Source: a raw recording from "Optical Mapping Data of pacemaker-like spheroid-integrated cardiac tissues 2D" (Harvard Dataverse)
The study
The collection holds calcium optical mapping of engineered tissues of neonatal rat ventricular cardiomyocytes (the sink) joined to pacemaker-like spheroids (the source). Four 2D recordings compare source/sink pairings; two 3D samples were each recorded four times in succession.

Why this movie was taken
It is the third of four repeats of one 3D tissue, S3_1, begun about 76 s after the first. Genetic modification and treatment are unrecorded. No stimulus is recorded and the camera's pulse output was off, so the tissue is inferred to be unpaced. Left: raw fluorescence (gamma 0.8). Right: dF/F of the same field, black 0 to white 0.3, brighter meaning higher calcium; indicator unknown. The tissue is a rounded rectangle with a neck and tab at right, the inferred spheroid site; other structures are unlabelled. The 400 frames, 10 ms apart, each average two 200 Hz camera frames and cover 15 to 19 s of a 30 s recording. Pixel size is unknown. dF/F is smoothed, with a running 3 s 10th-percentile baseline and no camera offset subtraction. Motion is uncorrected, so movement can alter dF/F at edges; glow outside the tissue is probably scattered light.

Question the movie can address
How, if at all, does the calcium signal vary over time and across the tissue, including the neck and tab?

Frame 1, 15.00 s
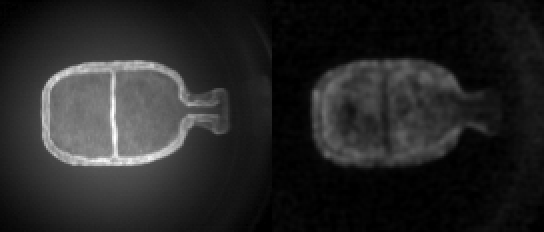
This engineered tissue joins many neonatal rat ventricular cardiomyocytes (the sink) to a small cluster of pacemaker-like cells, inferred to sit in the neck and tab. In such tissues generally, a source cell depolarises spontaneously and gap junctions pass current into its neighbours. Each recruited myocyte then admits calcium through L-type channels, triggers further release from the sarcoplasmic reticulum through ryanodine receptors, and contracts; SERCA and sodium-calcium exchange clear the calcium. A small source can fail here, because a much larger quiescent sink drains its current. With no stimulus recorded, the movie can test whether the tissue is active by itself, and where any activity begins.

At this moment the body's myocytes hold calcium modestly above their running baseline, well below the top of the dF/F scale. The elevation is patchy, somewhat stronger toward the periphery and lowest in part of the chamber farther from the neck. The neck and tab are weaker, mostly along their edges. The central bar is bright in raw fluorescence but low in dF/F, so its light is probably largely steady, from thick or non-excitable material. A single frame cannot separate a decaying transient from an early rise, so the direction of any spread is still open.

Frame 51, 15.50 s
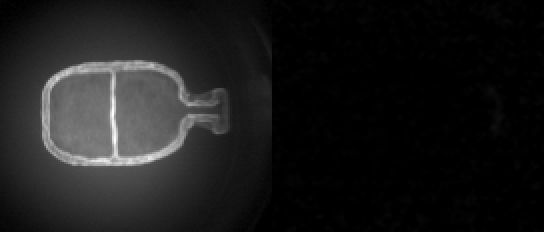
The body's myocytes are relaxing from a calcium transient. The elevation seen at 15.00 s was therefore the falling phase of a transient, not an early rise. Calcium drops steeply at first, to roughly a third of its starting elevation by about 15.17 s, then tails off to the baseline near 15.4 s. The patches fade in place in both chambers, with no obvious receding front, so the myocytes are clearing calcium nearly together. This slowing decline is what pumps produce as their substrate runs down. In rat ventricular myocytes SERCA does most of this work, with sodium-calcium exchange contributing more in neonatal cells.

By 15.50 s the body is quiet, but cells along the outer rim of the tab have begun a faint calcium rise, an arc that has built up since about 15.47 s. It is dim and lies on an edge, but it persists and grows over several frames and raw fluorescence gains there without a matching loss beside it, so noise or slight movement is unlikely. It is probably the first calcium rise in the inferred source, ahead of the sink. Growth into the neck and then the body would favour a source-driven beat.

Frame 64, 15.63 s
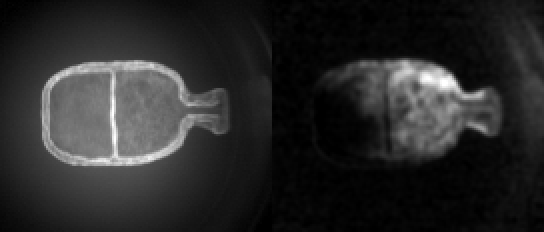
The inferred source has now driven its sink: a calcium wave starts in the tab and invades the body, so the faint arc was a real early rise. It stays dim until about 15.53 s, then strengthens at one corner of the tab and runs along one side of the neck by 15.56 s. It enters the adjoining shoulder by 15.59 s and recruits most of the near chamber by 15.63 s. The rest of the tab brightens steeply only as the shoulder is entered, so the early cells are a small part of it. The slow start and faster spread fit a small group of cells struggling to charge its neighbours until enough myocytes fire to sustain propagation, though a slow calcium rise inside the source cells before they fire is also possible, and calcium only indirectly reports voltage.

The front leads along the same side of the body, and the opposite side of the neck rises about 35 ms later, probably reflecting uneven coupling or thickness. Myocytes beyond the low-signal bar are already rising, so it does not block conduction; the far chamber is only partly recruited. Starting after a quiet interval favours a focal beat over re-entry, but does not prove that spheroid cells initiated it.

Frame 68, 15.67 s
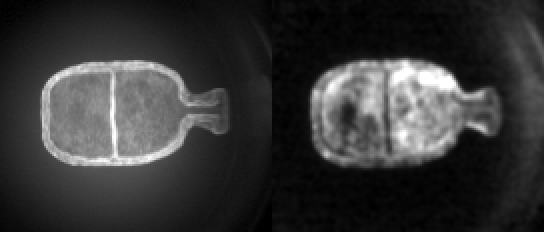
The wave has now engaged nearly the whole sink. Myocytes along the leading side and far rim are rising by 15.64 s. By 15.65 s calcium has climbed along the opposite side too, enclosing a low region in the far chamber that shrinks to a central patch by 15.67 s. The body takes about 60 ms from shoulder to far end. The tab led the shoulder by about 110 ms, but most of that was its slow, dim build-up; once the tab's leading corner rose steeply, the front needed only about 30 ms to pass the neck into the shoulder. The delay therefore lies mainly in how the source gets going, with at most modestly slower conduction through the neck.

Recruited myocytes keep gaining calcium after the front passes, as sarcoplasmic reticulum release outpaces removal, and raw fluorescence also rises in the far chamber. The tab changes little, suggesting that its earlier, smaller transient is nearing its peak. The lagging patch overlaps the region that was low at 15.00 s, so it probably has fewer or weaker responding myocytes, although late activation remains possible.

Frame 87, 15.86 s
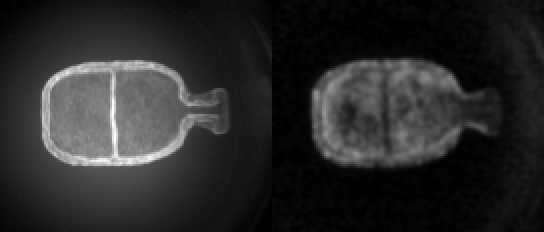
The sink has passed its calcium peak, and removal now outpaces release. Most myocytes peak near 15.70 s. The near chamber is already dimming by 15.73 s while the far rim stays high, so early decline broadly follows activation order. From 15.76 s both chambers fade together, with no receding front as sharp as the invading one, because each myocyte clears its own calcium, probably mainly through SERCA. The brightest areas reach the top of the dF/F scale, hiding their exact peaks.

The tab brightens slightly until about 15.70 s, then dims to a little under 40% of its own peak by 15.86 s. The near chamber is then at about 43% and the far chamber at about half, so the source recovers only slightly ahead of the sink; one neck edge stays relatively brighter. The far chamber's lagging patch rises only a little and then fades with its surroundings, which favours fewer or weaker responders over late activation.

The body still holds over a third more signal than at 15.00 s. If that earlier beat was alike, it preceded this one by more than 0.86 s.

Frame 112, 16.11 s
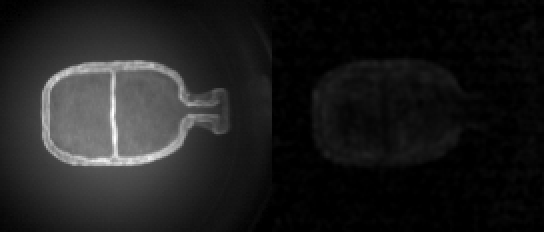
The sink's myocytes are finishing their recovery, clearing most of the calcium left from the beat. The body's elevation falls by roughly half by about 15.98 s and to about a third by 16.03 s, then slows to a faint residue at 16.11 s. This closely repeats the decline after 15.00 s, so removal, probably led by SERCA, seems to run at a similar rate from beat to beat. Such refilling would restore the sarcoplasmic reticulum store for the next release.

Both chambers fade in place and their patchiness flattens with them. The far chamber's weak patch shows no late rise, further supporting a smaller response there. One neck edge, where it joins the shoulder, outlasts the tab: it still holds about 15% of its peak at 16.11 s, when the tab is near 4%, through slower clearance or movement as the tissue relaxes.

No secondary rise interrupts the decay, and the tab shows no new activity yet. The source is therefore quiet in calcium, though any slow depolarisation would be invisible here. The body and tab pass their 15.00 s levels at about 15.91 s, so if the two beats were alike the preceding interval was about 0.91 s, and the same interval would bring the next tab rise near 16.4 s.

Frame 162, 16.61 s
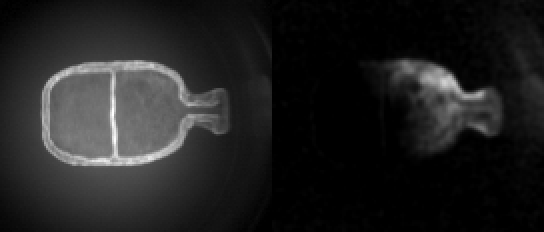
The inferred source has fired again and its calcium wave is invading the sink, so a second beat has started in the tab after a pause. The body's myocytes cleared their residue by about 16.28 s, and the whole tissue was quiet at 16.36 s. The first faint rise comes near the tab's trailing corner at about 16.42 s, spreads along the outer rim by 16.44 s, and reaches the leading corner only near 16.48 s before strengthening there. By 16.61 s the neck and much of the near chamber are rising, while the far chamber is silent except along the leading rim just past the bar.

The tab leads the shoulder by about 160 ms here, against about 110 ms in the first beat, so the source takes longer to get going. Sinoatrial cells show a comparable slow calcium rise before firing, built from local sarcoplasmic reticulum releases whose timing varies between cycles (PMC3695077); a few cells in the tab firing early and weakly would look similar. The steep front still leaves by the same side of the neck, suggesting a stable exit set by tissue structure and coupling. The repeated tab-first start strengthens the case for a focal pacemaker there, though it does not identify the cells.

Matching wavefronts gives an interval of 1.00 s, longer than the roughly 0.91 s inferred for the previous one, so the rhythm probably varies.

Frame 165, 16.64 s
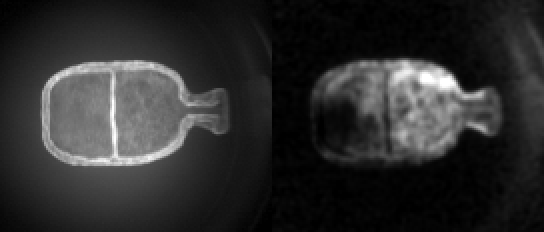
The calcium wave has crossed into the far chamber and is sweeping obliquely through it from the leading side. The near chamber's myocytes are all rising by 16.62 s, apart from small low spots that stay in place and are probably gaps or weak responders. Calcium appears just beyond the bar on the leading side at 16.62 s, runs along that rim toward the far end by 16.63 s, and rises along the opposite rim by 16.64 s, leaving a low interior patch; the far end and trailing interior have only just begun to rise. Myocytes beyond the bar reach half their rise about 10 ms after their near-side neighbours on both the leading and trailing halves, so the bar neither blocks nor markedly delays the wave. The trailing half looks later mainly because the front arrives obliquely and its response is smaller.

This stage matches 15.64 s, so the interval stays near 1.00 s and the route repeats, supporting fixed tissue structure over random wandering of the front. The shoulder's myocytes now reach the top of the scale while the tab changes little: the sink is amplifying calcium through its own release, and its spread no longer needs a growing signal from the source.

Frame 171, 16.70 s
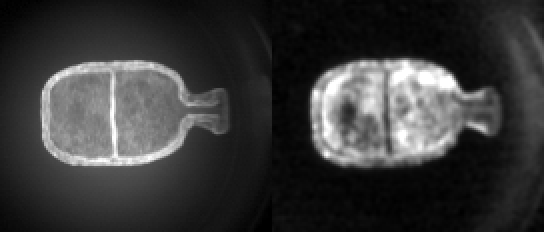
The sink's myocytes have finished being recruited and are now building toward their calcium peak. Calcium rises at the far end, in the trailing part of the far chamber and around the far rim at 16.65 s, and by 16.66 s only a central patch stays very low. The gain is steepest over these first 20 ms and then slows, as expected if sarcoplasmic reticulum release wanes while SERCA begins to catch up.

The near chamber, activated earlier, has almost levelled off, whereas the far chamber's inner rim keeps climbing and reaches the top of the scale by 16.70 s. The central patch keeps its outline and brightens only slightly, although it reaches half of its own small rise at about the same time as its surroundings. It also stands out in raw fluorescence as its neighbours brighten, so it probably holds fewer or weaker responders, as in the previous beat. The tab stays nearly steady, consistent with a smaller transient near its peak.

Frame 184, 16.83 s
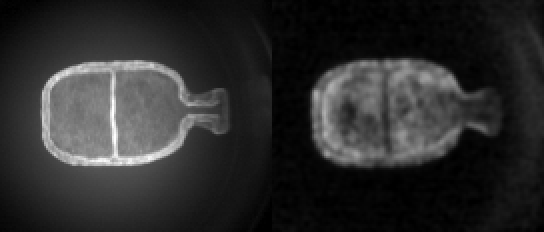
The sink has moved from peak to recovery, as its myocytes now remove calcium faster than they release it. The near chamber, recruited first, is already slipping from its peak by 16.72 s, while the far chamber's inner rim holds near the top of the scale until about 16.74 s. From 16.76 s both chambers fade in place, to roughly half of peak in the near chamber and 60% in the far chamber by 16.83 s, with raw fluorescence falling too. Each myocyte is probably resequestering its own calcium, mainly through SERCA, so no receding front forms.

The spatial pattern mostly scales down rather than changing: the far chamber's weak patch shows no late rise, again favouring a small local response. The tab and neck dim too, and the same neck edge outlasts them.

This stage matches 15.83 s, giving an interval of 1.00 s from the decay as well as the wavefront. Decay timing is thus a fair guide to beat timing, which makes a real rhythm change after the roughly 0.91 s interval inferred earlier likelier, although the beat before 15.00 s may have differed in size.

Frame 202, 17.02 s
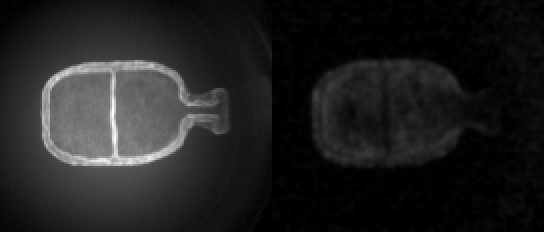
The sink's myocytes are clearing the rest of this beat's calcium, and no new activity has begun in the tab. The body's elevation falls to about half of its 16.83 s level by roughly 16.94 s and to about a third or less by 17.02 s. The time course is close to that of the previous beat, so calcium removal, probably led by SERCA, seems little changed between beats. If so, the myocytes would enter the next beat with similarly low cytosolic calcium, although their sarcoplasmic reticulum load cannot be seen.

Both chambers and the far rim fade together, and the weak patch stays lowest with no late rise. The tab recovers only slightly ahead of the body, from about a quarter of its own peak at 16.94 s to an eighth at 17.02 s, while the same neck edge again lingers, a repeatable feature of slower clearance or relaxation movement.

No secondary rise or re-entering wave interrupts recovery, which still fits separate focal beats. An interval near 1 s would put the next faint tab rise around 17.4 s and invasion of the body near 17.6 s.

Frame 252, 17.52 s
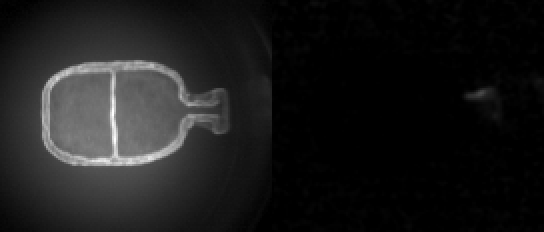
The inferred source has fired a third time, and its calcium rise is entering the neck while the sink is still silent. The body's myocytes cleared their last residue first: both chambers are very faint by 17.27 s and at baseline by 17.35 s. No local calcium rise appears in the body during this pause, so its myocytes seem to wait for the source rather than start beats themselves.

The first trace appears in the leading half of the tab at about 17.43 to 17.45 s, and by 17.52 s calcium is strongest at the familiar corner and along the leading side of the neck. The trailing corner, where the second beat first showed, is still silent. The first cells to rise therefore differ between beats, as if the lead passes among cells within the tab, while the exit along the neck stays fixed. Cells there are probably passing current through gap junctions into the still-resting shoulder.

The neck reaches the same stage as at 15.56 and 16.56 s, so the intervals are about 1.00 and then 0.95 s. This fits a fairly regular focal pacemaker whose rhythm varies by a few per cent.

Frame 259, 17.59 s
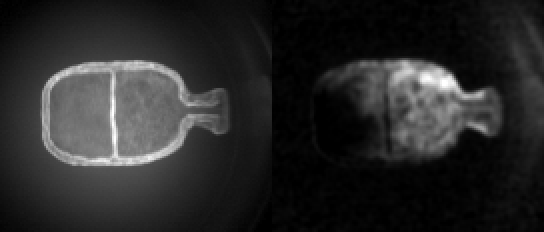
The inferred source has captured the sink for a third time: the calcium wave leaves the neck and sweeps through the near chamber within about 50 ms. The signal stays mostly in the tab and neck at 17.53 s while strengthening, then enters the leading shoulder by 17.54 s and fans out from the neck mouth by 17.55 s. It recruits most of the near chamber by 17.58 s. A slow build-up in the source followed by rapid invasion again fits a few cells charging a larger sink, after which each firing myocyte helps depolarise the next.

The tab's trailing corner becomes clear only around 17.55 s, after the leading shoulder, and the trailing neck edge rises with it. In this beat the focus therefore lies toward the leading corner, and the trailing corner is excited secondarily. In the second beat a faint trailing rise came first, so the leading site probably shifts within the tab.

By 17.59 s leading-side myocytes beyond the bar are rising, but the trailing far chamber is largely silent. This matches about 16.63 s, so the route repeats and the interval is near 0.95 s.

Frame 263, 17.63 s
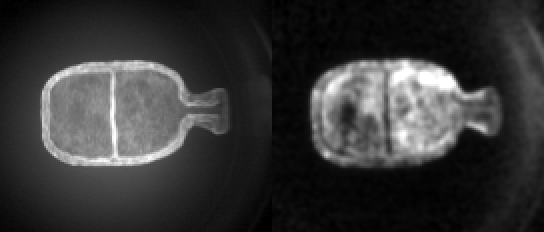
The wave has recruited almost the whole sink, with myocytes of the far chamber joining within about 40 ms. From the leading side beyond the bar, calcium runs along that side's inner rim by 17.60 s, while a fainter rise appears along the trailing rim around a still-low interior. The largest step comes by 17.61 s, when most of the far end and trailing half rise. Toward the far end, the trailing rim reaches half its rise about 10 ms before the interior beside it, so excitation probably arrives from both sides and converges there, and little unexcited tissue would remain to support re-entry.

Recruitment then gives way to local gain: by 17.63 s the same areas brighten in place, probably through continued sarcoplasmic reticulum release, while the tab barely changes. The central patch again stays lowest. Trailing myocytes just beyond the bar also stay dimmer than their leading neighbours across a fixed boundary, so a smaller response there makes them look later than they are.

This stage matches about 16.68 s, keeping the interval near 0.95 s.

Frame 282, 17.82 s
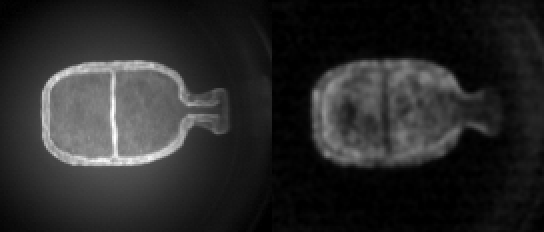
The sink's myocytes have passed their third calcium peak and moved into recovery, with removal now outpacing release. The far chamber's rim is still gaining calcium up to about 17.66 s and stays near the top of the scale at 17.69 s, when the earlier-recruited near chamber is already dimming. From 17.73 s both chambers fade in place, to about 40% of peak in the near chamber and half in the far chamber by 17.82 s. Tissue near the neck mouth is among the first to darken and the far inner rim among the last, so the activation order leaves a trace in recovery even though each myocyte probably clears its own calcium, mainly through SERCA.

The trailing area just beyond the bar stays dimmer than its leading neighbours through peak and decay. Purely late cells should have caught up or faded later, so a smaller local response now looks likelier there, as in the central patch. The tab and neck also dim, and the trailing neck edge again outlasts the tab.

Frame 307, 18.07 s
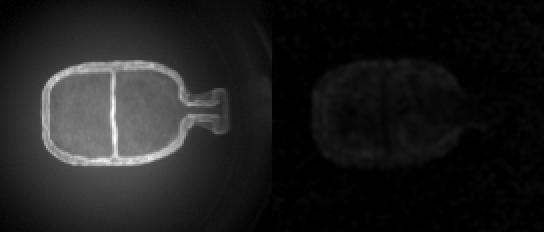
The sink's myocytes are completing their third recovery, and their calcium is now close to the resting baseline. The body's elevation roughly halves between 17.82 and about 17.92 s, then falls more slowly to a faint residue at 18.07 s, much as at 16.11 s, nearly two cycles earlier. This slowing is again what removal, probably led by SERCA, would give as cytosolic calcium runs down.

The repeated time course gives no sign of alternating long and short transients. Clearance therefore seems to keep pace with a beat about every second, although the running baseline could hide slow diastolic calcium build-up.

The far rim and leading shoulder lose their early contrast as both chambers fade together, and the weak patch shows no late rise. The tab falls to about 14% of its own peak by 17.95 s, only slightly ahead of the body, while the trailing neck edge lingers. No new source activity is visible yet; an unchanged rhythm predicts the first faint tab rise near 18.4 s.

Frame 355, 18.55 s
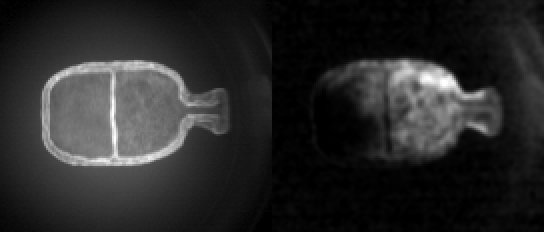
The inferred source has fired a fourth time and again captured its sink. The body's myocytes first finish recovering: their residue is barely visible at 18.23 s and gone by 18.31 s. A trace appears in the leading half of the tab by about 18.40 s, and calcium is clear at the leading corner and adjoining neck by 18.47 s, with a weaker patch on the outer rim; the trailing corner follows. Within the next 80 ms the wave recruits nearly the whole near chamber and crosses the bar on the leading side, while the trailing far chamber stays silent.

This front matches about 17.59 s, so the interval is again near 0.96 s, roughly 62 beats per minute, and each visible source beat has captured the body. Neonatal ventricular myocytes can beat spontaneously, yet none in the body visibly leads. The tab may therefore have faster diastolic depolarisation, while its narrow neck probably limits how much current the sink drains; in 2D cultures, separating pacemaker spheroids from the sink favoured source-led beats (PMC6864514). Control spheroids without the pacemaker gene were also spontaneously active in that study, so the repeated origin still does not identify the cells.

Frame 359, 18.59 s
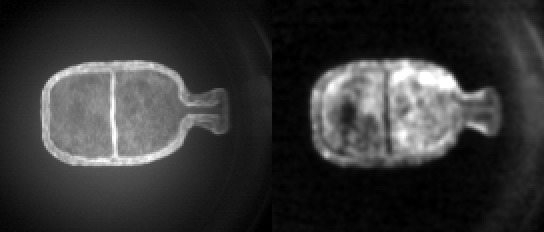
The fourth wave has recruited almost the whole sink, with the far chamber joining within about 30 ms. Myocytes beyond the bar on the leading side strengthen by 18.56 s and calcium extends along that rim, while a fainter rise follows the trailing rim around a still-silent interior. Most of the trailing half and far end rise by 18.57 s. A stretch of far outer rim near the trailing corner is still dark then and fills by about 18.58 s, as expected where excitation from the two sides meets, although 10 ms sampling and smoothing limit this timing.

That stretch is late but catches up, whereas the central patch stays low through 18.59 s, again favouring a weak response there. Elsewhere recruited myocytes brighten in place, probably through continuing sarcoplasmic reticulum release, while the tab barely changes.

This stage matches about 17.63 s, keeping the interval near 0.96 s. The repeated route suggests that myocytes recover excitability fully enough between beats for stable conduction.

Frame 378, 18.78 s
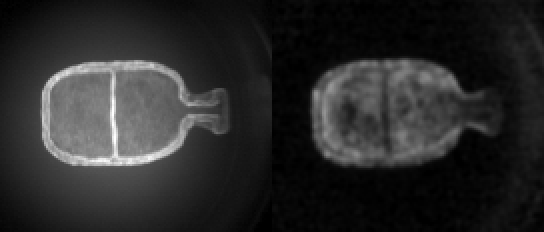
The sink's myocytes have passed their fourth calcium peak, and removal now outpaces release. The far chamber's trailing rim was still filling at 18.59 s and has largely caught up by 18.62 s, so it was mainly late. The central patch and the interior just beyond the bar on the trailing side stay dim through peak and decay, which again points to weaker local responses.

Near-chamber myocytes, recruited first, are already dimming by 18.65 s, while the far inner rim is still near the top of the scale. Tissue by the neck mouth darkens clearly by 18.69 s, and the far rim stays brightest until about 18.75 s. Both chambers otherwise fade in place, as expected if each myocyte clears its own calcium, probably mainly through SERCA. The tab fades too, outlasted by the trailing neck edge.

The stage matches 17.82 s, so recovery also keeps the 0.96 s rhythm. No alternation in size is evident, though clipped peaks could hide small differences.

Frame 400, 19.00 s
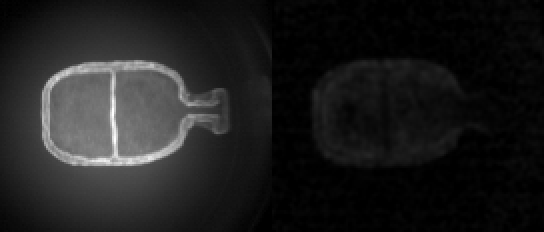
The sink's myocytes are clearing their fourth calcium transient, and the source shows no new activity. Calcium in the body falls to roughly half its 18.78 s level by about 18.88 s, then more slowly to a faint residue at 19.00 s. This matches the previous recovery, so removal, probably led by SERCA, is keeping pace with the rhythm. Both chambers fade in place and their contrasts scale down together. The far chamber's weak patch stays lowest with no late rise, while the trailing neck edge again outlasts the tab.

Across the movie, four visible beats each begin in the tab, enter by the same side of the neck and capture the body, at intervals of about 1.00, 0.95 and 0.96 s. The first faint rise shifts within the tab from beat to beat, but the steep front always leaves by the leading corner. A focal pacemaker in the tab, perhaps a small group of cells rather than one fixed spot, explains this better than re-entry, because the tissue falls quiet between beats. Which cells initiate it, and whether modification matters, remains unresolved. A steady rhythm would put the next tab rise near 19.4 s, beyond this window.

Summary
This tissue behaves as a small source driving a large cardiomyocyte sink. Its body is recovering from an earlier beat at 15.00 s and is quiet by 15.4 s. Four calcium waves follow, each first detected as a faint rise in the tab (near 15.47, 16.42, 17.43 and 18.40 s). After 100 to 160 ms of slow build-up a steep front leaves by the same tab corner and side of the neck and invades the near chamber (15.63, 16.61, 17.59 and 18.55 s), crossing the low-signal bar to recruit nearly the whole far chamber within about 40 ms. Calcium peaks near 15.70 s and at similar delays in later beats, then both chambers fade largely in place, reaching a faint residue by 16.11, 18.07 and 19.00 s. Gap-junction current probably carries the beat. Each myocyte then amplifies calcium by sarcoplasmic reticulum release and removes it, probably mainly through SERCA. The intervals are 1.00, 0.95 and 0.96 s, about 62 beats per minute, with no stimulus recorded and no local body beats seen.

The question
The movie clearly shows how calcium varies over time and space. It rises and falls rhythmically, starting in the tab, crossing the neck, then filling the near chamber (15.63 and 17.59 s) and far chamber (15.67 and 17.63 s). The tab's transients are smaller than most of the body's, and the tab recovers only slightly before it. All four beats capture the body, and the quiet pauses (16.36 and 18.31 s) favour a focal origin over re-entry. The eleven waves followed from onset in the other three recordings of this tissue also start in the tab. It answers only partly why. Spheroid identity, genetic modification and membrane voltage are not shown, absence of pacing is inferred, and clipped peaks and edge motion limit amplitude comparisons.

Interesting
1. The tab brightens faintly for 100 to 160 ms before the shoulder fires, yet the steep front then needs only about 30 ms from tab corner to shoulder and 60 ms to cross the body. Most of the lead is therefore slow build-up in the source rather than conduction delay. It could be a late diastolic calcium rise, as in sinoatrial cells (PMC3695077), or a few cells straining to charge their neighbours. The timing is well supported, the cause is not. Simultaneous voltage mapping at higher magnification, ryanodine and varied neck widths would test it.

2. A far-chamber patch stays weak in every beat without catching up, although it begins to rise with its surroundings. It probably has fewer or weaker responders. The pattern is certain; the cause is not, since thickness or dye loading could contribute. Staining for α-actinin and fibroblasts, or ratiometric calcium imaging, would help.

3. The first faint rise moves within the tab, near the trailing corner in the second beat and in the leading half in the third and fourth, while the exit stays fixed. The rhythm is also not strict: the decay at 15.00 s implies a preceding interval of about 0.91 s if that beat was of similar size, and intervals in the other recordings range from 0.87 to 1.11 s. Competing cells in the source could produce both. The link is a guess; the full 30 s recordings could show whether the first site predicts the next interval.

